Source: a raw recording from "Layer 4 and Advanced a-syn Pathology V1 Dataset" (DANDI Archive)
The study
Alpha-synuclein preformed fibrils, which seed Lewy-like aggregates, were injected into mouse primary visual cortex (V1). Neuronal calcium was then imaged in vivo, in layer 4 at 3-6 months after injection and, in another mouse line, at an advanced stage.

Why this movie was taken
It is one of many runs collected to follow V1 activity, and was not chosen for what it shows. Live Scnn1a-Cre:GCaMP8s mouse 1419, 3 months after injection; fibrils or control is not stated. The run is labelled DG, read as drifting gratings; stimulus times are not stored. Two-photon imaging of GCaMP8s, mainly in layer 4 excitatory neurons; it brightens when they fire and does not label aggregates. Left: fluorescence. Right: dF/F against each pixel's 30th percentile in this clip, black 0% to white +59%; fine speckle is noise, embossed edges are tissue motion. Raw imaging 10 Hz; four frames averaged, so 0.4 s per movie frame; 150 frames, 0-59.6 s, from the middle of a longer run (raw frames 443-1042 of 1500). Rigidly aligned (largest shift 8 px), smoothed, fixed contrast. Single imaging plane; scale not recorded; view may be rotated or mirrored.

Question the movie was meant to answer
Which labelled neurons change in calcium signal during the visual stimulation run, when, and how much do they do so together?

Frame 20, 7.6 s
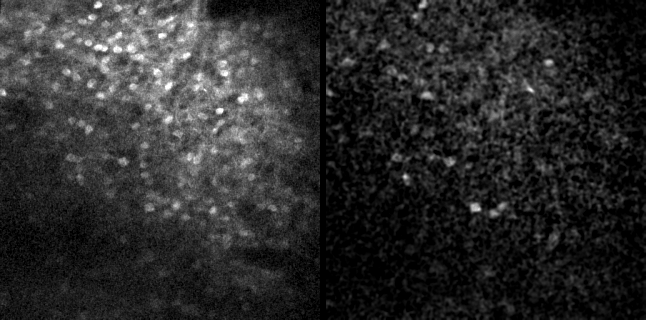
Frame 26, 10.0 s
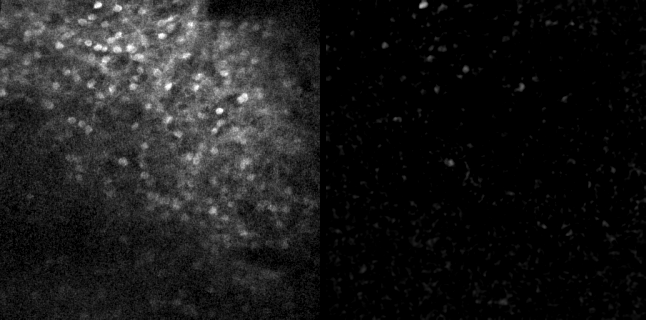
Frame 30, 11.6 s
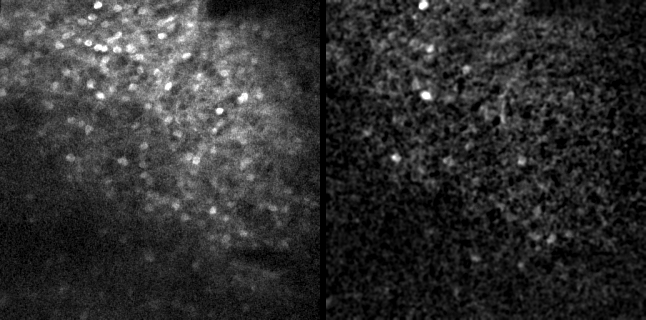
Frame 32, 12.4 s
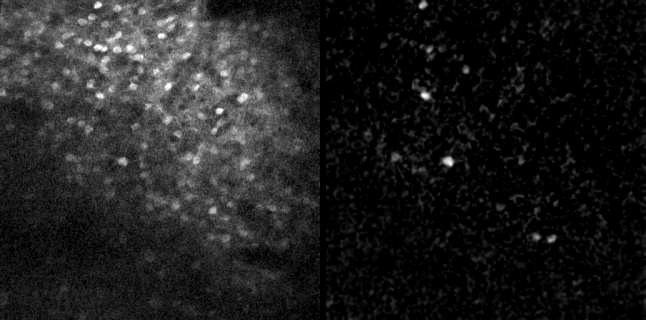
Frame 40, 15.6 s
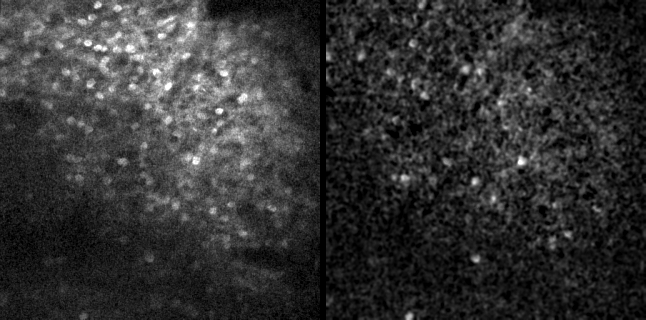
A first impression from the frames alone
The 'off-beat' group bursts share a phase, about 0.4-1.6 s before each shared surge. The notes treat rises at 18.8, 22.4, 26.8, 30.8, 38.8, 50.4 and 54.4 s as separate off-beat events. Against the 4.0 s beat (3.6, 7.6 ... 59.6 s) nearly all fall 0.8-1.2 s before the next step. Individual cells repeat in this window. One upper-band soma is up at 3.2, 6.8, 22.0, 30.8, 38.8 and 42.4 s. One far-edge soma is up at 22.4, 30.8, 50.4 and 54.4 s, and another at 30.4, 34.0, 50.8 and 54.4 s. This suggests two ensembles per cycle: a soma-dominated early one with little neuropil, then a neuropil-dominated one. The early phase could be grating onset, an off response, a different drift phase, or anticipation of a regular stimulus. Temporal expectation is known in V1, but it is only a guess here. The displayed frames are a selection, so the pattern needs the full traces.

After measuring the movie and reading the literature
Some neurons consistently lead each shared activity wave
While activity in this mouse's visual cortex rises and falls every four seconds during stimulation, a small set of neurons tends to brighten about half a second to a second before the common peak, and most of them do so again in a second stimulation run but not during spontaneous activity.

Three tests count against the stronger form of this finding. Stimulus logs, which would say what the early cells respond to, do not exist here. A two-group model loses to one continuous spread at standard neuropil correction. And only 1 of 63 well-separated ROIs locked in both runs leads the field by more than 0.8 s in both. What remains is narrower but real.

The labelled layer 4 field brightens together every 4.0 s. That period is the largest spectral peak in 5 of 5 grating-labelled runs and is missing from the one spontaneous run, so it most likely follows the stimulus. Of the five cells named, three are clearly locked and lead the common peak, by about 0.6 s for the upper-band and one far-edge soma and 1.5 s for my best mid-band match. One is borderline here but clear in the sister run. The lower-margin cell, as I located it, is not locked.

Across the field, 75 of 140 active ROIs lock: 19 lead by 0.4-1.6 s, 41 are within 0.4 s and 14 lag. Cells keep their place in a second run of this mouse: circular correlation 0.92 over 63 well-separated ROIs, and 16 of 18 early ROIs lead again against 3 of 53 late ones. By a strict test, 9 of 153 lead by 0.4 s or more and are locked in both runs. Groups defined in that run give the expected order in 15 of 15 cycles here and 6 of 15 in the spontaneous run. Scored on held-out cycles, early cells repeat clearly in mice 1419 and 1845 (10 of 11), weakly in 1461 (5 of 9), and are nearly absent in 1004 (1 cell).

Motion is at most 0.5 px and the beat scales with brightness here; early ROIs remain without neuropil subtraction. Frame averaging limits timing to 0.4 s but is shared by all pixels. Neuropil ramps through the early window, so it is not a soma-only phase.

The likely reading, inferred, is that V1 cells differ in when they respond to a repeating stimulus. Visual cortex recordings fall into transient, sustained, rising and stimulus-off types (PMC12094227), and ramping before the next stimulus occurs without training (PMC10849505). Onset, offset and anticipation cannot be told apart here, and nothing can be said about fibrils. What is new is only the case: a stable order among layer 4 cells across two runs of one mouse.

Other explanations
(1) Two discrete ensembles per cycle, early somatic and late neuropil: about 7%. For: group means differ in time in both runs; alpha 0 mildly prefers two Gaussians. Against: one continuous distribution at alpha 0.7 and 1.0; neuropil ramps through the early window.
(2) Anticipation of a regular stimulus: about 3%. Tests needed: stimulus log, omitted gratings, a naive mouse; none can be run. Published pre-stimulus ramping was present without training (PMC10849505) or tied to OFF responses and possibly expectation (PMC12094227).
(3) Spatial phase of a slow drift: about 5%. For: fixed phase per cell. Against: field modulated together, phases concentrated (R1 0.70). Needs stimulus parameters.
(4) Motion, light leak or neuropil over-subtraction: under 3% for the core effect; against: checks, and 13 of 15 early ROIs lead again without subtraction. Mouse 1845 had a positive brightness intercept (+1.18), so a small additive part cannot be dismissed there.
(5) Chance: under 1% for the population in mouse 1419; fully possible for the lower-margin cell and for mouse 1461.
(6) Fibril effect: cannot be tested, group not stated.

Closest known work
Nearest: PMC12094227 (opened by passages). Spiking data from mouse visual cortex fall into five response types: transient, sustained and gradually rising STIM-ON, and two STIM-OFF types up between stimuli. Same: cell-specific timing in a repeated stimulus cycle. Differs: 250 ms natural images in a task, known stimulus times. Left as new: only that layer 4 Scnn1a cells in this dataset keep such an order across two runs, in one mouse.
PMC10849505 (passages): L2/3 calcium; one set active early in grey, another ramping to its end, present at baseline; other layer, sub-second sequences.
PMC5519560 (passages): neuropil in L2/3 strongly modulated by gratings; warns that too large a neuropil correction delays response peaks.
PMC6971207 (passages): Scnn1a layer 4 calcium with gratings; no such phase analysis in passages read.
PMC7092962 (passages): nearly all layer 4 cells respond to gratings; 0.8 Hz imaging, no phase.
PMC8643497 (opened): alpha-synuclein mouse cortex calcium imaging; no match for grating or visual stimulation.

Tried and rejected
Two-peaked phase histogram after regressing neuropil: not kept, as it fades with fixed or no subtraction. Direction sequence from cycle-by-cycle population similarity: no consistent period. Onset histogram: dominated by the step frame in this run, and locking p 0.10 in the sister run, so whole folded traces were used. Earlier claim that early leaders repeat in 4 of 4 DG movies: narrowed after held-out scoring. Early and late groups were not shown to fire on the same cycles: their cycle means correlate -0.3. Light leak and motion tests negative in this run.
Could processing have made it? Averaging four raw frames limits timing to 0.4 s, so a 0.4-0.7 s lead is one to two frames, but every pixel shares the same averaging, and scan delay within one 0.1 s raw frame is too small to order cells. The dF/F panel baseline was not used for the tests; traces come from the left panel. The excerpt gives 15 cycles of a 150 s run, so stability over the full run is not tested. A single plane cannot exclude out-of-plane signal. Values are 8-bit, converted back, with 0.1% saturated pixels.

